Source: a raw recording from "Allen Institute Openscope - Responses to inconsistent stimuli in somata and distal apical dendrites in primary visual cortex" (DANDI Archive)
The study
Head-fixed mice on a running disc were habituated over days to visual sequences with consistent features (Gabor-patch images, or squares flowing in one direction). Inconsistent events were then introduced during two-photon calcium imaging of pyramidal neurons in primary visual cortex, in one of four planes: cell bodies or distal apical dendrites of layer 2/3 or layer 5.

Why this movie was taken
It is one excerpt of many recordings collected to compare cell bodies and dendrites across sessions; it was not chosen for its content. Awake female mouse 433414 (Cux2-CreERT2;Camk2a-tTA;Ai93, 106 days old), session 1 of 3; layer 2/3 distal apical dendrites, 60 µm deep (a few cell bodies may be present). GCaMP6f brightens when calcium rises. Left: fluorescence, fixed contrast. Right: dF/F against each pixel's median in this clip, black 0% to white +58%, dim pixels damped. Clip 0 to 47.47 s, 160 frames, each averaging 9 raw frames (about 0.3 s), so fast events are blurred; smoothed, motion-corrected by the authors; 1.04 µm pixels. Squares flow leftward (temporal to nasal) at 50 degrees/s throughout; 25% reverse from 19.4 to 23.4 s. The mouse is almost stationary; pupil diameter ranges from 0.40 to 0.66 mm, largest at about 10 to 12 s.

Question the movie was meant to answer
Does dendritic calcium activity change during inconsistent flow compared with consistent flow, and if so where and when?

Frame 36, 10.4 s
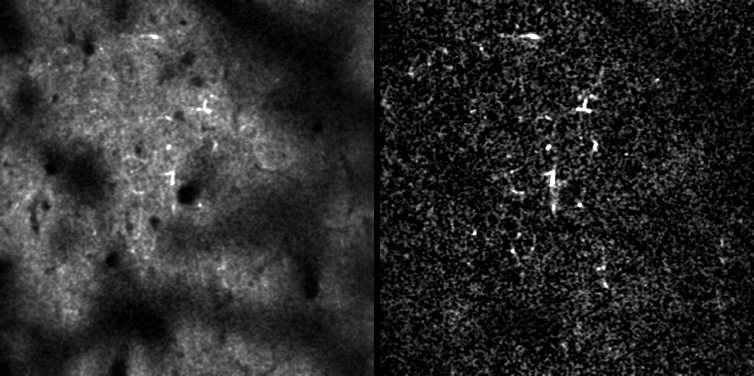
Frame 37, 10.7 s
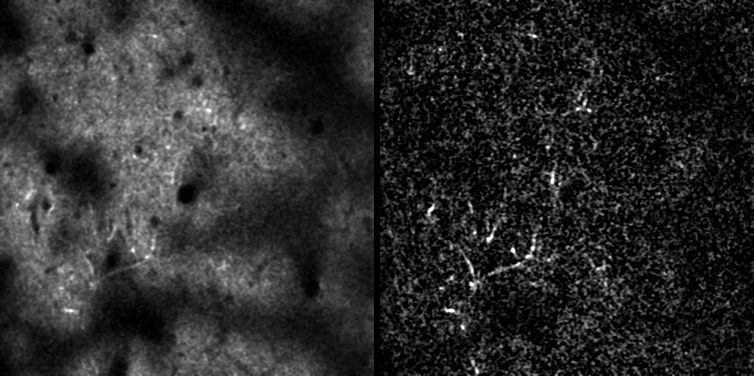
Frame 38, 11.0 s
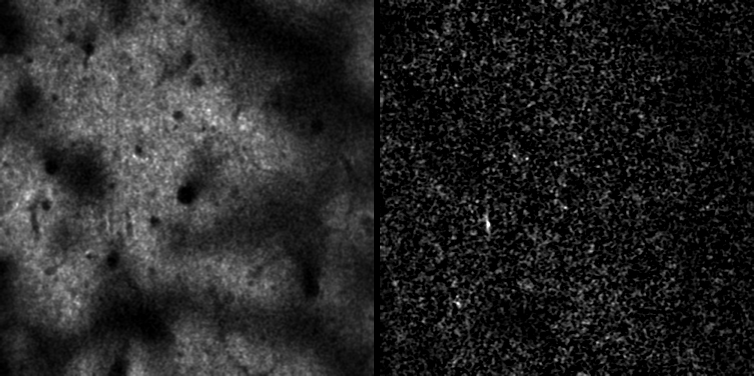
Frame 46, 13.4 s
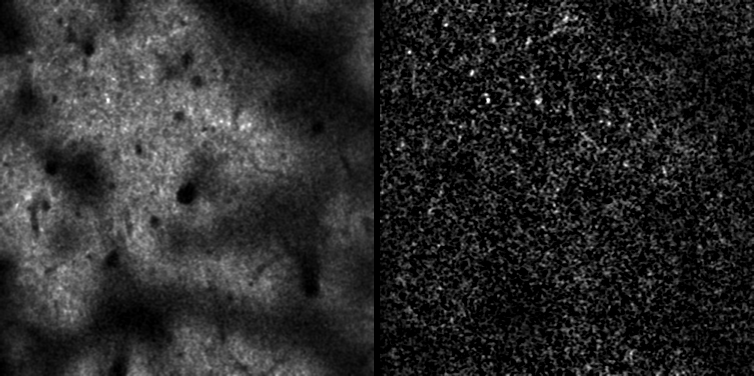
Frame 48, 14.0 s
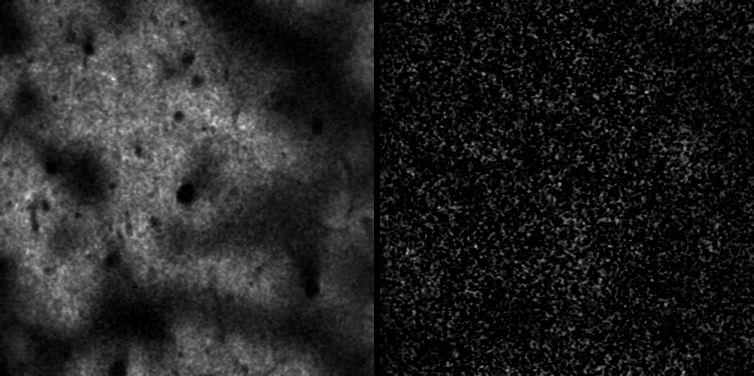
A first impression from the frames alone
A probable branch point lights fully in two bouts but only in small, different parts at other times. Seen: all three arms light strongly at 10.4 and 11.9 s. Within the same small area only a compact spot or spots light at 14.6 s (toward the left arm), 17.6 and 44.5 s (toward the right), and 26.9 and 37.9 s (just below the junction, at matching places). Inference: if this is one dendrite, it shows both whole-branch events, expected from back-propagating or dendritic spikes, and local events such as spine input or confined NMDA-receptor calcium. If not, several crossing processes share the site. Either case bears on whether layer 2/3 tufts can be active locally, a question left open by the layer 5 work cited in the notes.

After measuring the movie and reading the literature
Small flashes at a branch: neighbours or parts
A fork-shaped dendrite in mouse visual cortex brightens as a whole in two bouts and small spots flash on or beside it in five other frames; two of the four spot sites lie off the fork and suggest neighbouring fibres, two lie on it, and this recording cannot settle whether the dendrite acts in parts.

Whether a layer 2/3 tuft dendrite can carry calcium in one small stretch cannot be settled here: the necessary tests, a structural stack and full-rate traces, were unavailable. The fork is one case, with two bouts and five spot frames in 47 s.

The observation holds. Three arms rise together at 10.4 and 11.9 s (z 7-14), and all five listed spot frames are real (z 5.8-12.8) with the field still to 0.1 px.

The spots occupy four sites. Two are off the fork: a bar 2.8 px below the left arm (14.6 s), and a spot 4-5 px below the junction (26.9, 37.9 s), where a whole-branch event is almost dark. Two are on it: the streak at 17.6 and 44.5 s, with 22 of 29 bright pixels inside the fork, and a faint left-arm spot accompanying the below-junction spot. The arm tips stay dark in four of five spot frames, so those are not dim whole-branch events. A blind decomposition separates the spots from the fork, but separation alone does not say they are other cells.

Evidence for neighbours: the off-axis sites; six distant companions of the fork at or near baseline in four of five spot frames; ordinary spot density, four against a field median of three; and, across six movies, confined events inside bright footprints at the displaced-footprint rate, 54 against 51.2, while scaled copies are 63 against 0.5.

Evidence against: two of four sites lie on the fork. The companions are raised at 26.9 and 27.2 s (mean z 1.6 and 2.5), as if the fork's own cell were weakly active. At 14.6 s all arm tips are slightly raised (z 2.2-2.8). Neighbouring spot sites correlate outside the bouts (0.27-0.64), above shifted nulls, though overlap contributes. This mouse's two flow movies lean towards more confined events than expected, 20 against 11.5, whereas another movie falls below, 2 against 8.4, so displaced footprints are a coarse null.

I infer that most spots come from crossing or adjacent neurites (about 65%), and leave about 20% for the reading in which the two on-fork sources are local events of this dendrite. The optical section itself can superpose neurites, and 0.3 s averaging can merge successive events.

The dataset paper says segments often intersect and also allows independently active segments of one neuron. Kerlin and colleagues show both confined activity and the crossing hazard; Francioni and colleagues warn of the same hazard in layer 5. Nothing new is established; the example is unresolved.

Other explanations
A. Local spine, NMDA-type or short-branch calcium in the fork's own dendrite, about 25% for at least one site. For: S2 and S4 are on the fork, S1 is within spine reach, partners are raised at f91-92, and S2, S3 and S4 share activity. Against: S3 is 4-5 px away, and arms and partners are dark in f60, f128 and f150 (a local event predicts this too, so it is weak evidence). Spot density is at field level.
B. Dim whole-branch events seen only at their brightest point: under 5% for f60, f91, f128, f150 (arm tips dark, template nearly dark at S3); for f50 a dim whole event under a separate bar is possible (tips z 2.2-2.8).
C. Lateral motion, under 1%. Axial motion is not directly tested.
D. Noise or display artefact, under 1%.
E. The fork is itself two crossing dendrites, about 10%: arms correlate 0.67-0.76 overall but 0.25-0.32 outside the bouts, where noise dominates.
RAW DATA HANDLING: nine-frame averaging (0.3 s) can merge successive events into one picture, so joint frames such as f128-129 may not be simultaneous; smoothing and resizing can blur 1-2 px offsets but not make a spot 4-5 px off. Projection through the thickness of one optical section can by itself superpose separate neurites, which is the main account. The clip is one 47 s excerpt, so 2 bouts and 5 spot frames are the entire sample.

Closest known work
Nearest: PMC6821494 (Kerlin 2019; opened). L2/3 and L5 dendrites in motor cortex with a soma or trunk reference: most dendritic transients coincide with global events, some single-spine and branch-specific activity is shown, and crossing axons and boutons "would otherwise appear as strongly independent dendrite or spine activity". Same: whole-branch plus confined events, and the crossing hazard. Differs: motor cortex, structure resolved.
PMC6974354 (Francioni 2019; opened): sparse L5 tufts in awake V1; branch-specific transients under 3%; contamination from other neurites, and spine signals in small ROIs, can be taken for local dendritic activity. Differs: L5, GCaMP6s, reconstructed cells.
PMC10192216 and PMC10860604 (opened): same dataset, no single-branch test. PMC7001879: search result only, not opened. Smith 2013: known only through citations.
Left as new: nothing beyond one unresolved example in a densely labelled L2/3 tuft plane.

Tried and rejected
Far-field frame correlation gave small values (f36 vs f41 only 0.09) and was replaced by shared-peak counts. Those counts (f36 and f41 share 6 peaks, null mean 1.06, maximum 5; f41 shares none with f50, f60, f91 or f128; f36 shares 2 with f128, p 0.23) use a hard threshold and missed the raised partners at f91-92 that a check found; I no longer rest on them. One remote peak shared by f60 and f150 is not significant (p 0.07), and the S3/S4 events share no partner above null. Counting all small events inside bright footprints gave an excess in 5 of 6 movies (34 vs 9.7 in the main movie); splitting off scaled copies removed most of it. Registration to the other two sessions worked moderately (NCC 0.70, 0.87), but the fork was not recognised there. My earlier claim that dim events keep the fork shape holds for f40 but is marginal for f35 at the arm tips.

